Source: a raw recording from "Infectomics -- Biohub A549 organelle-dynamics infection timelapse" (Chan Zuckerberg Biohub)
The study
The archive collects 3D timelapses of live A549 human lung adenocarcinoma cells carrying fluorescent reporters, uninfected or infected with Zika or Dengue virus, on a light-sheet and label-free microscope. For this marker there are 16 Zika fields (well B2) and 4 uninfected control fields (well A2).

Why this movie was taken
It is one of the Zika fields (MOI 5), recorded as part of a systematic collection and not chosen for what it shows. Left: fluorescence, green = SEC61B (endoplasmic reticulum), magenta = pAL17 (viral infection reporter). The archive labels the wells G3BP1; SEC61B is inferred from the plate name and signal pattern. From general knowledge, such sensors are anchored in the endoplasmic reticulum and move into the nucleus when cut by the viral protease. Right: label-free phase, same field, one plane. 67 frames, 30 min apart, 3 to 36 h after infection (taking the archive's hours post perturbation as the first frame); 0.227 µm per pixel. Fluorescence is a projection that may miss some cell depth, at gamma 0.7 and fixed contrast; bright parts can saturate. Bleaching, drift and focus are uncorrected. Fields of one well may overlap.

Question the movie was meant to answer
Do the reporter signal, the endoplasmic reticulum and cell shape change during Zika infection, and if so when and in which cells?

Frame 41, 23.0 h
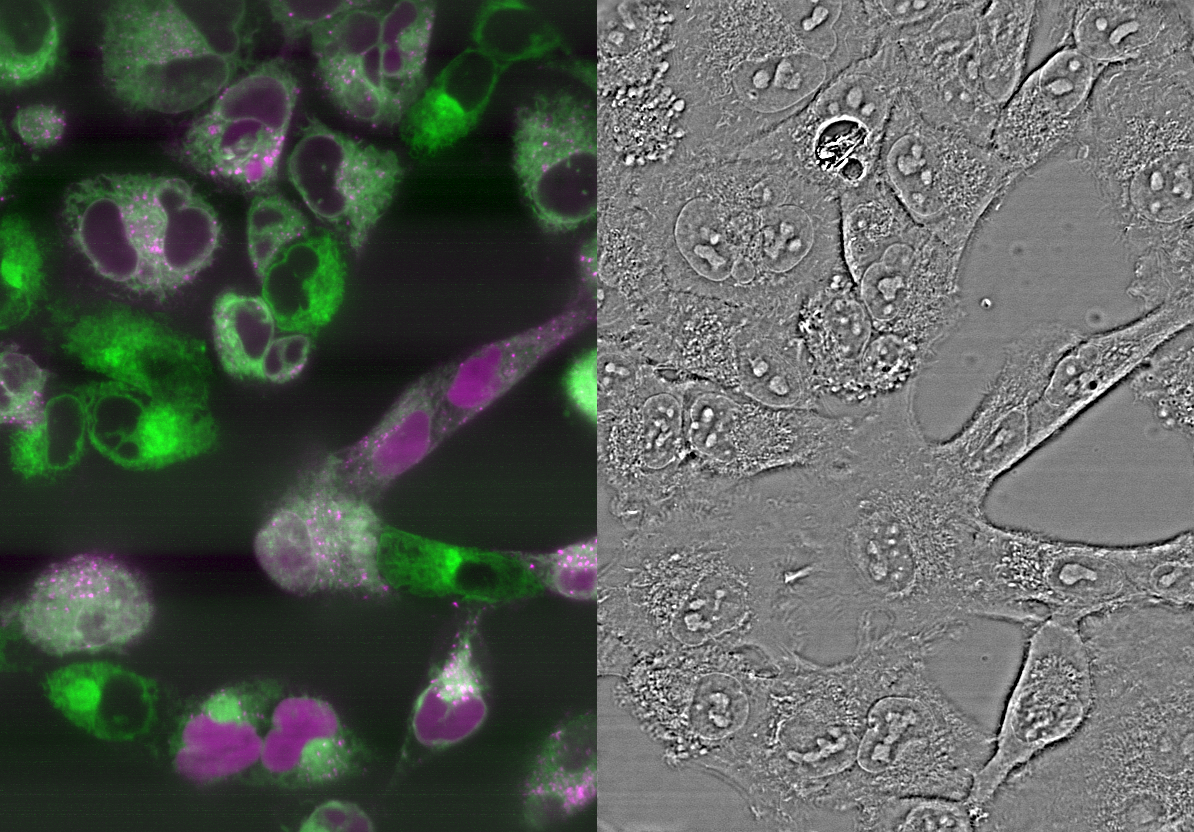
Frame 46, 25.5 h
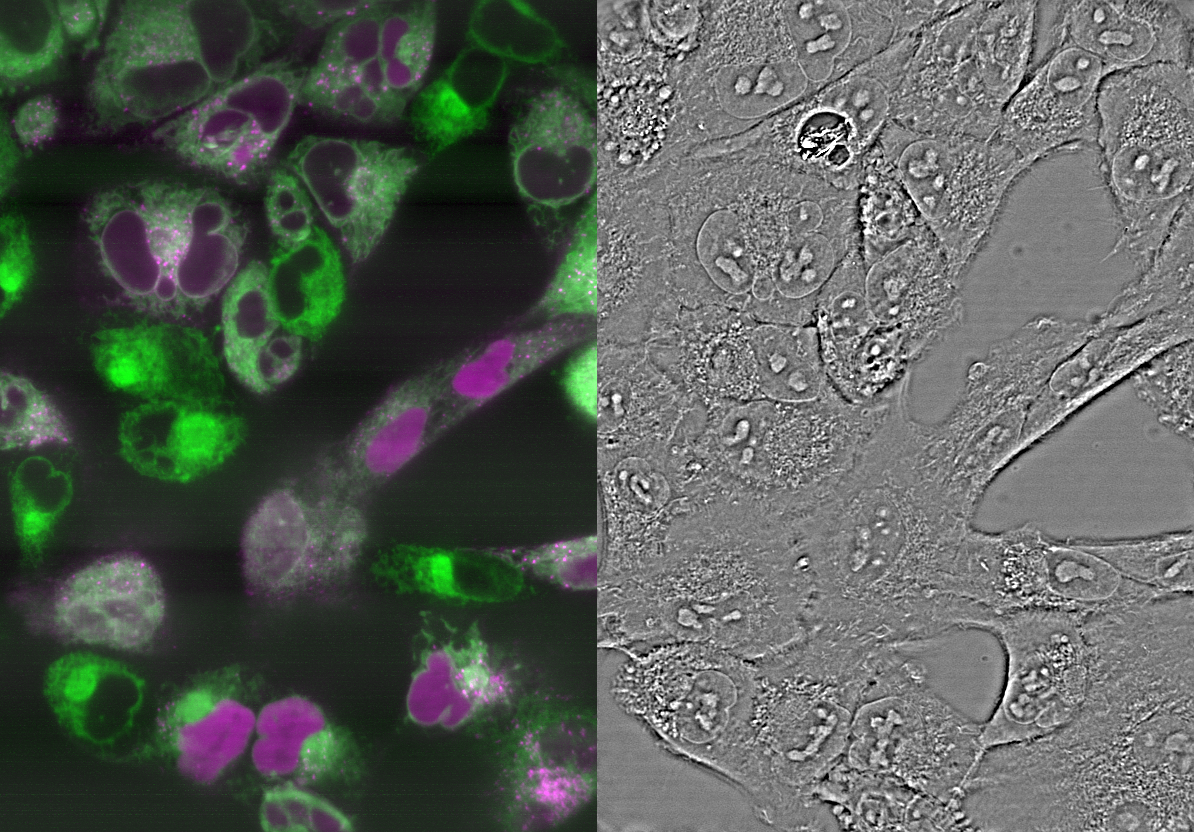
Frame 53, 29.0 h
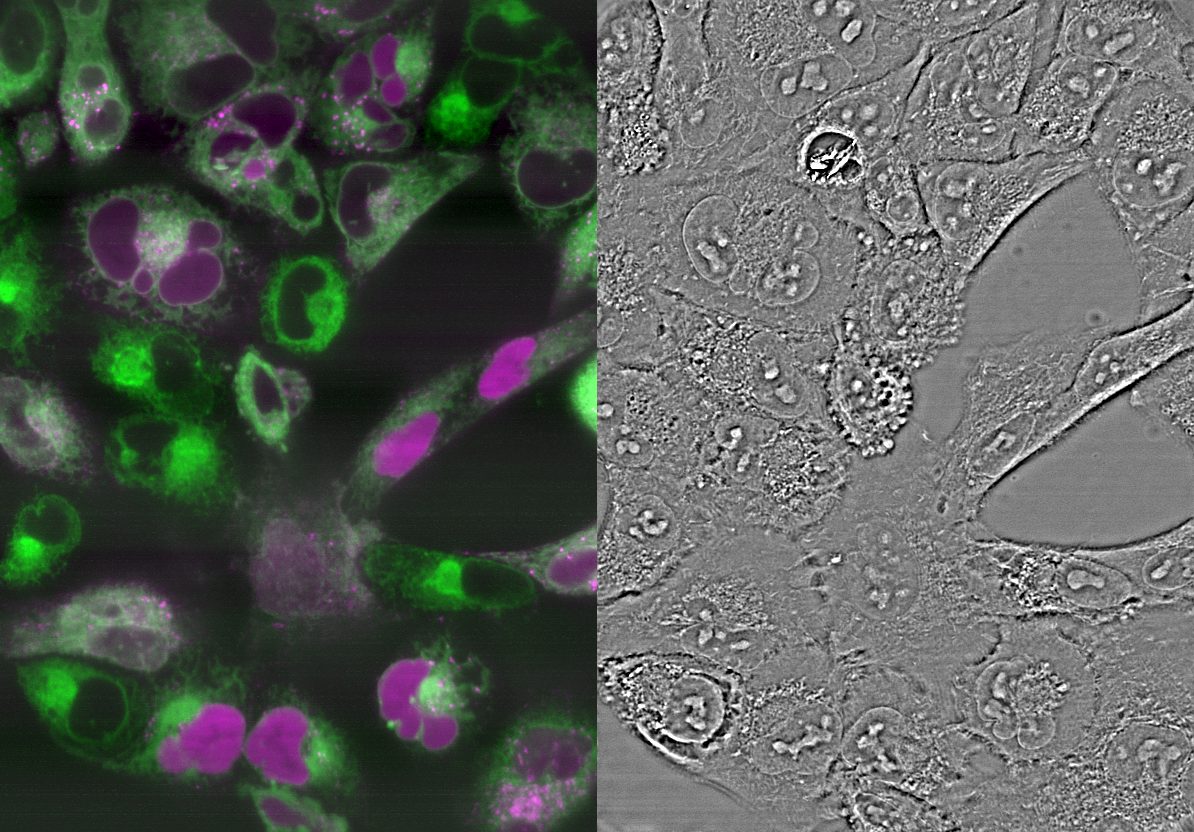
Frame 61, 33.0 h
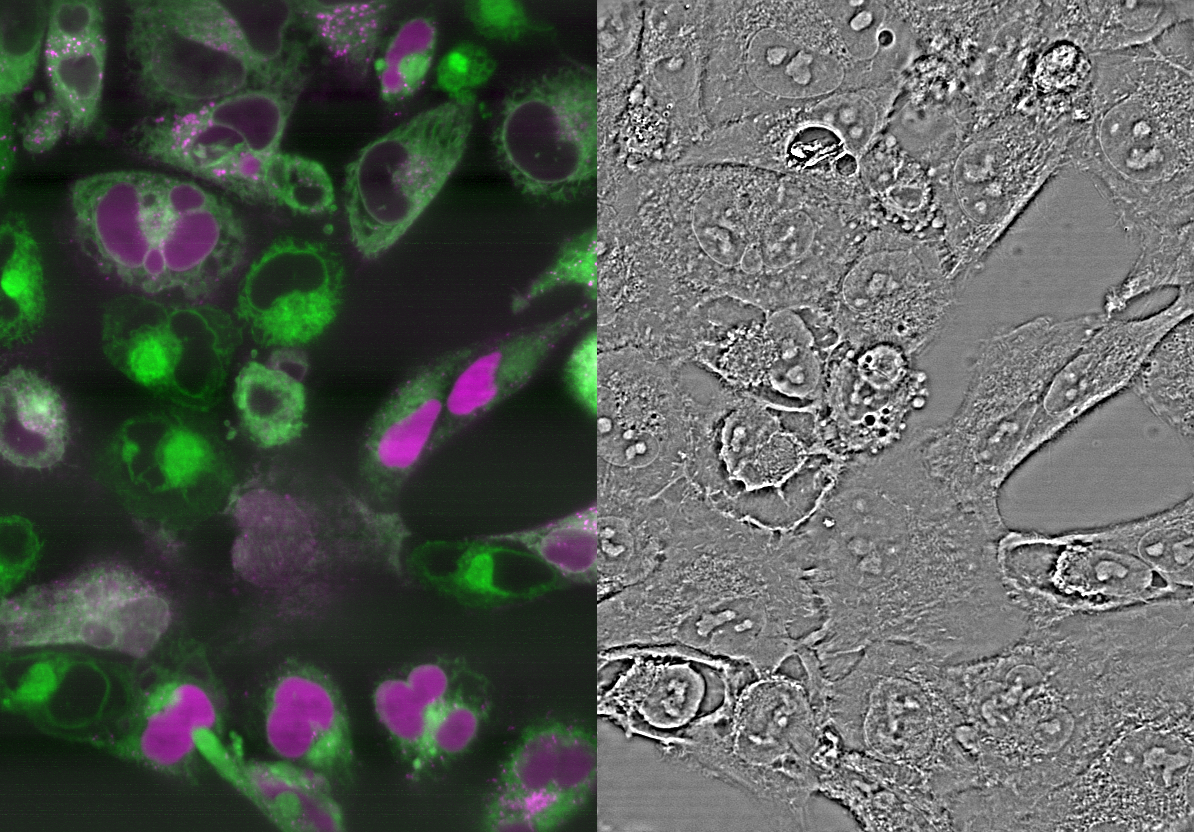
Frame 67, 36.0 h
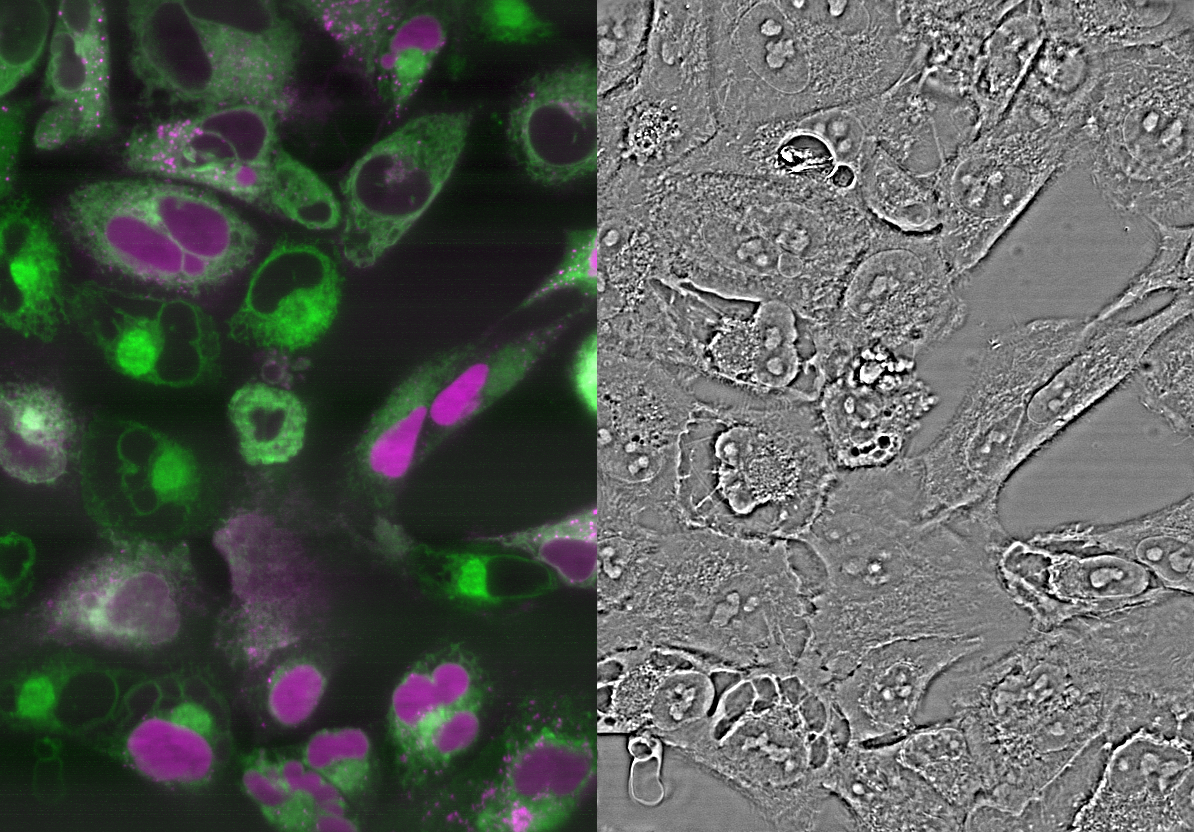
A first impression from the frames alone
Cell contraction with thick ragged phase borders falls on sensor-poor, SEC61B-bright cells and largely spares sensor-positive ones. Seen: at least four sensor-poor cells with compact ER masses develop thick, ragged phase rims from about 29-31 h onward, the two adjacent ones nearly together. The spindle daughters, migrating cell and multinucleate cell, with clear nuclear sensor and often ER masses, stay flat. The notes say shape tracks sensor poorly, but the pattern looks closer to an inverse relation. Inference: high SEC61B load may sensitise cells to infection, abundant sensor may act as a decoy substrate for the protease, or sensor-poor cells may simply be further along in infection. The rims may also mark the edge of a contracted organelle-rich zone, because faint SEC61B seems to extend beyond one of them.

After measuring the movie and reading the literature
Late cell retraction also hits sensor-bright cells
Late in Zika infection some cells draw the nucleus and clustered endoplasmic reticulum into a sharply bordered inner body; in one field four of five such cells carried little infection sensor, but five strongly sensor-bearing cells in two other fields did the same, so low sensor is not required and a weaker bias stays undecided.

What was not tested comes first: no tracked survival model, no sorted or non-cleavable sensor cells, and no viral or cytoskeletal stain. Cause is therefore open, and one count leans towards the first reader: by hand, 4 of 10 sensor-poor and 6 of 50 sensor-positive Zika cells clearly retract, p=0.052.

The borders themselves are real. Four sensor-poor cells with dense ER masses in the main field acquire thick contours between about 27 and 31 h, scoring 18-47% where none of 31 uninfected cells passes 9.2%. They are not simply cell edges: a thick inner contour encloses nucleus and ER mass, and weak SEC61B continues to a second, outer contour. The reader's closing remark about an organelle-rich zone is the best part of the finding. Some cells also form SEC61B-lined peripheral voids.

Low sensor is not required. Six of the ten clear cases are sensor-positive: the left cell of the lower pair late in the main movie, three cells in field 003002 and two in 000001. The main-field excess (4/7 against 1/9, p=0.11) does not recur in the other three fields (0/3 against 5/41, p=1.0), but three sensor-poor cells test that weakly. Sampling also favoured the reader's result: sensor-poor cells were counted only when ER-rich. The automatic score shows no sensor or SEC61B association, but it picks up edges, debris and mitosis and cannot settle the matter.

The simplest account is a late infection-linked stage that both kinds of cell can reach, with a possible difference in timing. The two adjacent cells are too few to argue for synchrony. Controls lack the pattern in the frames viewed, but there is one control well and one infected well. Single-plane phase and projected fluorescence could distort the contours; they are unlikely to create a border that develops gradually in single cells beside flat neighbours.

No paper accompanies the dataset. The nearest opened paper shows vimentin and microtubule cages around ER/replication mass, the latter also around the nucleus, in Zika-infected A549. Zika ER concentration and ER vacuolation are known as well. A similar reporter left dengue yield unchanged, mild evidence against a decoy effect. Equating the inner body with the published cages is my inference; staining tubulin, vimentin and dsRNA after live imaging would test it. What is left as new is a modest live view of known late pathology.

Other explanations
1. Sensor-poor cells are further along in infection or progress faster: about 20%. For: pooled excess p=0.052; lower-left sensor-poor cell rims at about 27-29 h, its sensor-positive neighbour only at about 34-36 h, though both had ER masses by about 17-19 h (overview). Against: one field; unequal selection, because sensor-poor cells entered the count only if ER-rich while sensor-positive cells entered with or without masses, which favours this result.
2. Sensor acts as decoy substrate: about 5%. For: same excess. Against: very bright sensor cells retract; a comparable ER-anchored reporter did not change dengue yield (U2OS). Not tested here.
3. High SEC61B sensitises: about 5%. Against: no correlation with the score, though the score is noisy. Not tested here.
4. Crowding, mitosis, free edges or focus: about 5% for the two-contour set; it does explain the mitotic cell and several high scores.
5. ER vacuolation of paraptosis type rather than cytoskeletal retraction: about 35%, overlapping the main explanation. For: SEC61B-lined honeycomb voids in 000001 (465,355), frames 59-65. Against: other cells show a flat, cleared margin.

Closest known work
Nearest opened: PMC13288479 (passages): in Zika- or WNV-infected A549 a vimentin cage encloses clustered ER/replication vesicles and a microtubule cage encloses these with the nucleus. Same cells, virus and geometry; fixed stains, no phase border, and no sensor comparison in the passages read.
PMC10754076 (part opened): live Zika ER concentration beside the nucleus in HeLa from about 16 h; >80% of infected cells by 32 h. Matches the ER mass; no rims in the part read.
PMC6971992 (passages): review citing Monel 2017 on ER-derived vacuoles and paraptosis-like death; Monel not opened.
PMC9640912 (part opened): ER-anchored protease reporter, dengue yield unchanged; no rim scoring in the part read.
PMC8699624 (opening only): Zika viroplasm with surrounding microtubules. PMC9555206 (opening only): Zika vacuoles as a paraptosis signature.
Left as new: only the live phase view and its timing after the ER mass; not searched exhaustively.

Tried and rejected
Rejected: sensor-poverty as a requirement (6 of 10 clear cases are sensor-positive); rims as simply cell edges (a second outer contour persists in profiled cells); right cell of the lower pair as retraction (mitosis). Not rejected: a weaker sensor-poor excess (pooled p=0.052).
Score weakness: high values at free edges, debris and neighbours (main K 30%, 000001 r 26%). Field overlap: best correlation of frame-1 green images between Zika fields 0.48-0.71, against 0.60-0.62 for unrelated control fields and 1.0 for a synthetic 60% overlap, so no overlap was detected above the 8% area searched; smaller overlaps or displaced views are not excluded.
Raw-data artefacts: phase is one plane and fluorescence a projection, so rim and ER need not lie at the same height and a height change could sharpen or hide a contour. Gradual, cell-by-cell onset over many frames, with flat neighbours and unchanged controls, argues against global focus, drift, bleaching or splicing. Projection may blur inner against outer contours; sensor just below the display black point would be missed, so sensor-poor does not mean sensor-free.

